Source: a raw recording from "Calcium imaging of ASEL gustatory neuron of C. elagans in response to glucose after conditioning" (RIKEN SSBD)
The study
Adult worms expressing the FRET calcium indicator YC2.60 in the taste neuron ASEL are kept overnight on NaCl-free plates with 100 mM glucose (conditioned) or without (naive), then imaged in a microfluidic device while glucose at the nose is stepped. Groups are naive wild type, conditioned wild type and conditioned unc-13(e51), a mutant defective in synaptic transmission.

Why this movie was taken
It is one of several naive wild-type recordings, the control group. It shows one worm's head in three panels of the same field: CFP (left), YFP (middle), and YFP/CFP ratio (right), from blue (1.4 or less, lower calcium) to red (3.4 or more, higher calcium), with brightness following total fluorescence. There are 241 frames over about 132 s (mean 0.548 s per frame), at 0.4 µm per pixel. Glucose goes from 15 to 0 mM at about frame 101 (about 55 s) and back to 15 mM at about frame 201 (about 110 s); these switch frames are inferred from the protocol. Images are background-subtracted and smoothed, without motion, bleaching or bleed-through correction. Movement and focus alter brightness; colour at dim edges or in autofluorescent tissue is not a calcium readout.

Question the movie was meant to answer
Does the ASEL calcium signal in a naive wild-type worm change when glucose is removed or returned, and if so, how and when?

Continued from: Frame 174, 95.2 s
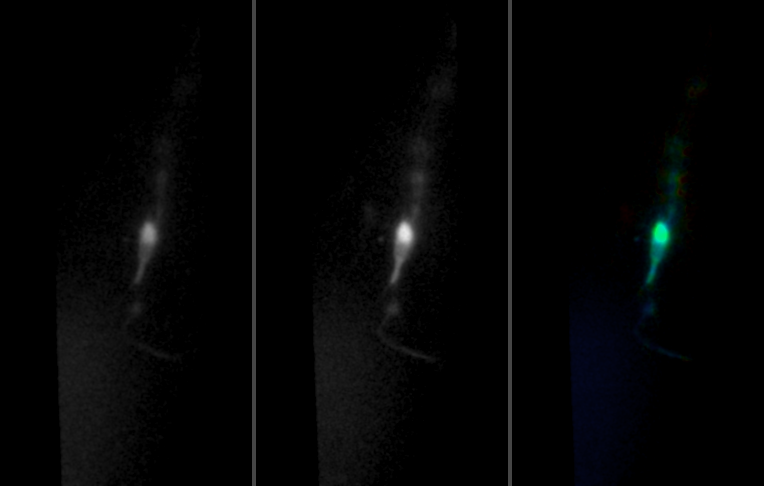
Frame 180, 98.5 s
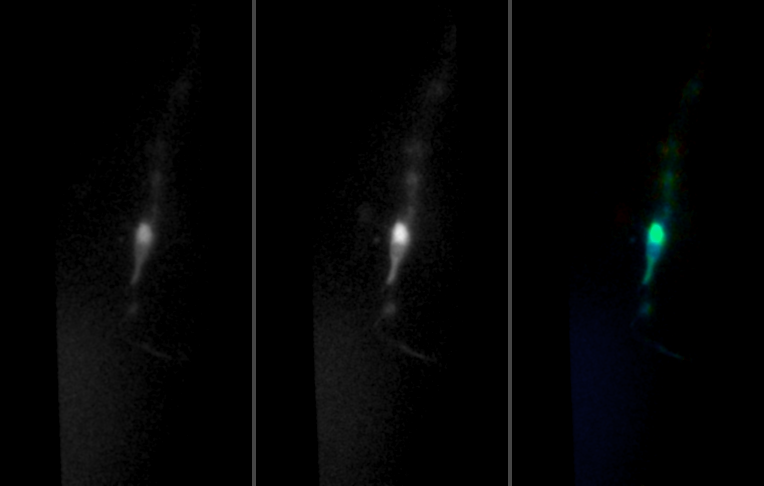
ASEL's calcium stops falling while glucose is still absent, so the late step noted at 95.2 s ends in a wavering low level rather than a continued decline. The soma ratio changes little through 96.2 s, edges up at 96.8 to 97.4 s, then eases slightly, finishing at most a little higher than at 95.2 s. The far part of the tapered process rises and eases at about the same time, while its base stays low. A brief, slight depolarization admitting calcium through voltage-gated channels could lift both, with extrusion soon catching up. However, CFP and YFP show no clear opposite change, and the excursion is no larger than the pre-switch wander, so it is not a second response. Glucose return is still about 11 s away.

The head drifts slightly sideways as the axon's hooked bend fades, probably leaving focus, so an optical contribution remains possible. The swelling also reads a little higher at the end, but it is too dim to show calcium entry.

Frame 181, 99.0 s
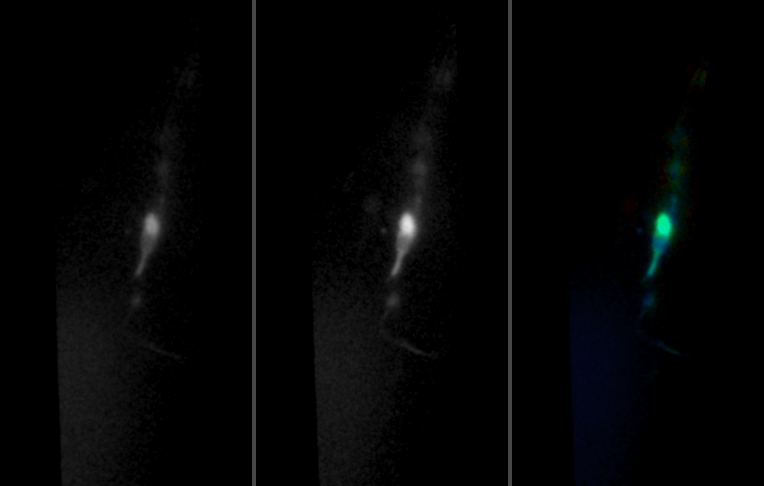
ASEL's soma stays at a low calcium level with glucose still absent. Its ratio is flat or very slightly lower than at 98.5 s, and CFP and YFP show no clear opposite change. The small excursion around 97 s therefore does not build into renewed activity, and calcium entry and extrusion are probably close to balance about 11 s before glucose is due back. The far part of the tapered process holds too, with its base still low. The swelling now reads lower again, which supports treating its slight rise at 98.5 s as a focus or noise effect rather than calcium entry.

The head moves quickly away from the axon side and somewhat sideways. The diffuse band travels furthest, then the soma, with the swelling and axon segment following less, so the tissue lengthens or bends as it slides, probably under head-muscle activity. The axon's hooked bend returns to focus in YFP, as expected if its fading by 98.5 s was optical.

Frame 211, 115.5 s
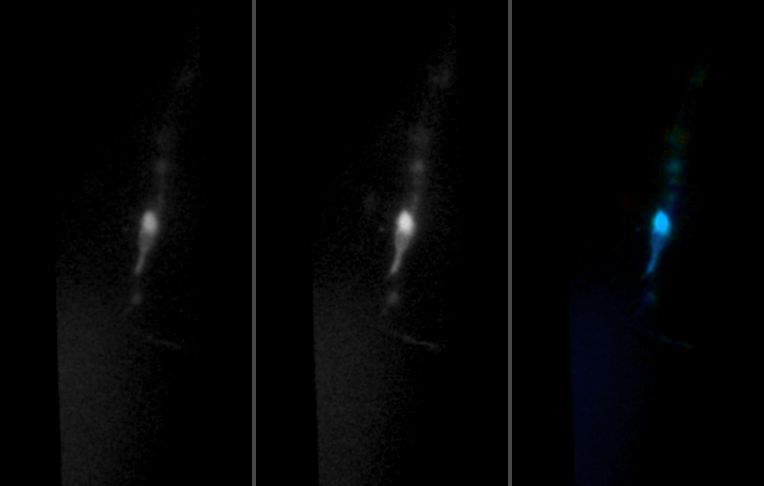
ASEL's calcium drops when glucose is due back, the opposite of its rise on removal. The soma ratio first eases to about 2.02 by 101.8 s and then stays level near 2.0 through 110.0 s, so the balance suggested at 99.0 s had not quite been reached. It falls distinctly between 111.1 and 112.8 s, to about 1.82, and only a little more by 115.5 s, to about 1.78. That is the level held just before removal, so the drop removes what remained of the response. Returning glucose probably hyperpolarizes the cell and cuts tonic entry through voltage-gated channels while extrusion continues. An osmotic or flow effect at the switch remains possible, as does a late recovery step unrelated to glucose, like the ones near 74 and 93 s.

From 110.0 to 115.5 s CFP brightens by about 6% while YFP dims by about 5%, with the head hardly moving, so this is real FRET loss. The long level stretch before it and the abrupt step make gradual YFP bleaching a poor explanation. The tapered process falls together with the soma. The axon is too dim to time.

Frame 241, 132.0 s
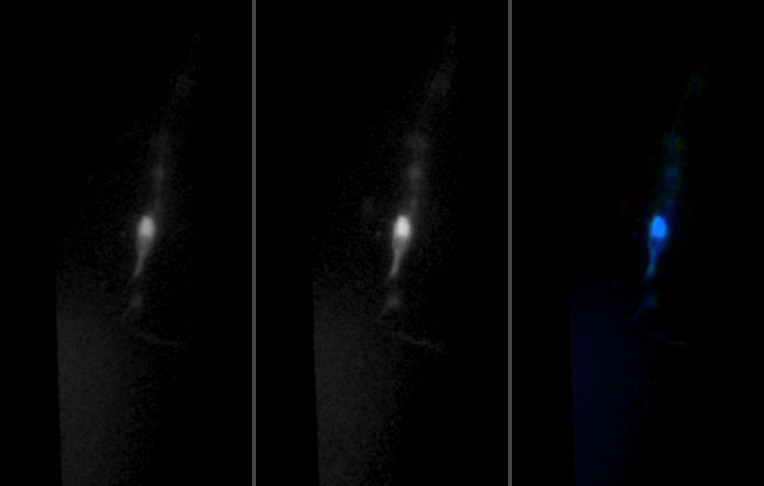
ASEL's calcium keeps sinking after glucose is due back, so the drop at 115.5 s was the fast start of a longer fall rather than a new plateau. The soma ratio declines without rebounding, most clearly through 123.8 s and then more slowly, from about 1.78 to 1.60. This is its lowest level in the movie and about 11% below the level just before removal. Sustained hyperpolarization that reduces tonic voltage-gated entry, with extrusion and slow calcium release from YC2.60, would fit. CFP brightens steadily, by about 9%, while YFP dims by only about 2%. YFP bleaching would instead cost more YFP light than CFP gains, so it is probably a minor contributor here, and weaker FRET is the better reading.

The tapered process falls with the soma. Its far end reads higher again only at 132.0 s, as the soma slides toward the nearly stationary axon, which favours an optical effect over local calcium entry.

This naive cell therefore shows a strong, transient rise after glucose removal and a smaller fall after its return, an OFF-type pattern; one worm and inferred switch times cannot exclude osmotic or flow effects.

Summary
ASEL converts chemical change at the nose into membrane voltage and calcium, which YC2.60 reports as a YFP/CFP ratio. In 15 mM glucose (0 to 55.0 s) the soma ratio stayed low and wandered: about 2.0 at first, 2.1 near 4 to 8 s, a low of 1.67 at 38.5 s, then a rebound to about 1.8. When glucose was due to be removed, the ratio rose from the next frame (about 55.5 s), reached the top of the scale, about 3.5, by 59.4 s and held to about 61.6 s, with YFP up and CFP down. It then fell while glucose was still absent, but unevenly: a shoulder near 2.8 to about 73.7 s, a quick drop by 74.8 s, mid-scale by 85.2 s, a near-level stretch to 91.9 s and another drop to 2.14 by 94.1 s, then about 2.0 from 102 to 110 s. When glucose was due back, the ratio fell from 1.97 to 1.82 between 111.1 and 112.8 s, then sank to 1.60 at 132.0 s. Probably voltage-gated entry drives the rise, and adaptation plus extrusion the recovery. The movie does not test these mechanisms.

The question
Yes for removal: this cell gives a large, transient calcium rise, nearly doubling the ratio in about 4.5 s. CFP and YFP move oppositely with little head movement, so bleaching or motion cannot explain it. In the three other naive recordings examined, the ratio also climbs sharply from the same frame, which supports the inferred switch time. For return, the answer is probably yes: the ratio breaks downward 1 to 3 s after the inferred switch and ends below its level before removal. CFP gains about 16% from 110.0 to 132.0 s as YFP loses about 7%, and the other three naive cells also fall after the return, so bleaching is not the main cause. How much of this fall is suppression by glucose, and how much the end of recovery, remains open. Osmotic or flow effects are uncontrolled, and four worms do not give a group statistic.

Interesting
1. The response is OFF-type, opposite to ASEL's known NaCl ON response (PMC6401061). Glucose may tonically suppress ASEL, directly or through other neurons. One conditioned unc-13 recording also rises sharply at removal, so strong synaptic input seems unnecessary at least after conditioning; peptides are not excluded. The polarity is fairly certain, its cause unknown. Step NaCl and glucose in the same cell, use osmotically matched sorbitol and flow-only switches, and repeat in naive unc-13 and unc-31.

2. The far tapered process leads the soma. At about 55.5 s it has made almost half of its rise and the soma about a sixth; near 68 s it keeps a little under half and the soma nearly two thirds. The swelling and axon behave similarly, though noisier. High surface-to-volume ratio, or local channels, could explain this. My confidence is fairly high for the lead itself, moderate for the cause. Test with fast, registered confocal imaging, a calcium-insensitive control and calcium-channel mutants such as egl-19.

3. Recovery is uneven: two slow stretches each end in a faster drop (73 to 75 s and 92 to 94 s) with the head nearly still. The cell may have depolarized states that end abruptly; plateau-like, EGL-19-dependent depolarization is known in ASEL (PMC6401061). Lost peptide or synaptic input is another option. My confidence is low to moderate from two small events in one cell. Test with longer glucose removal, a voltage indicator, and egl-19, unc-13 and unc-31 mutants.

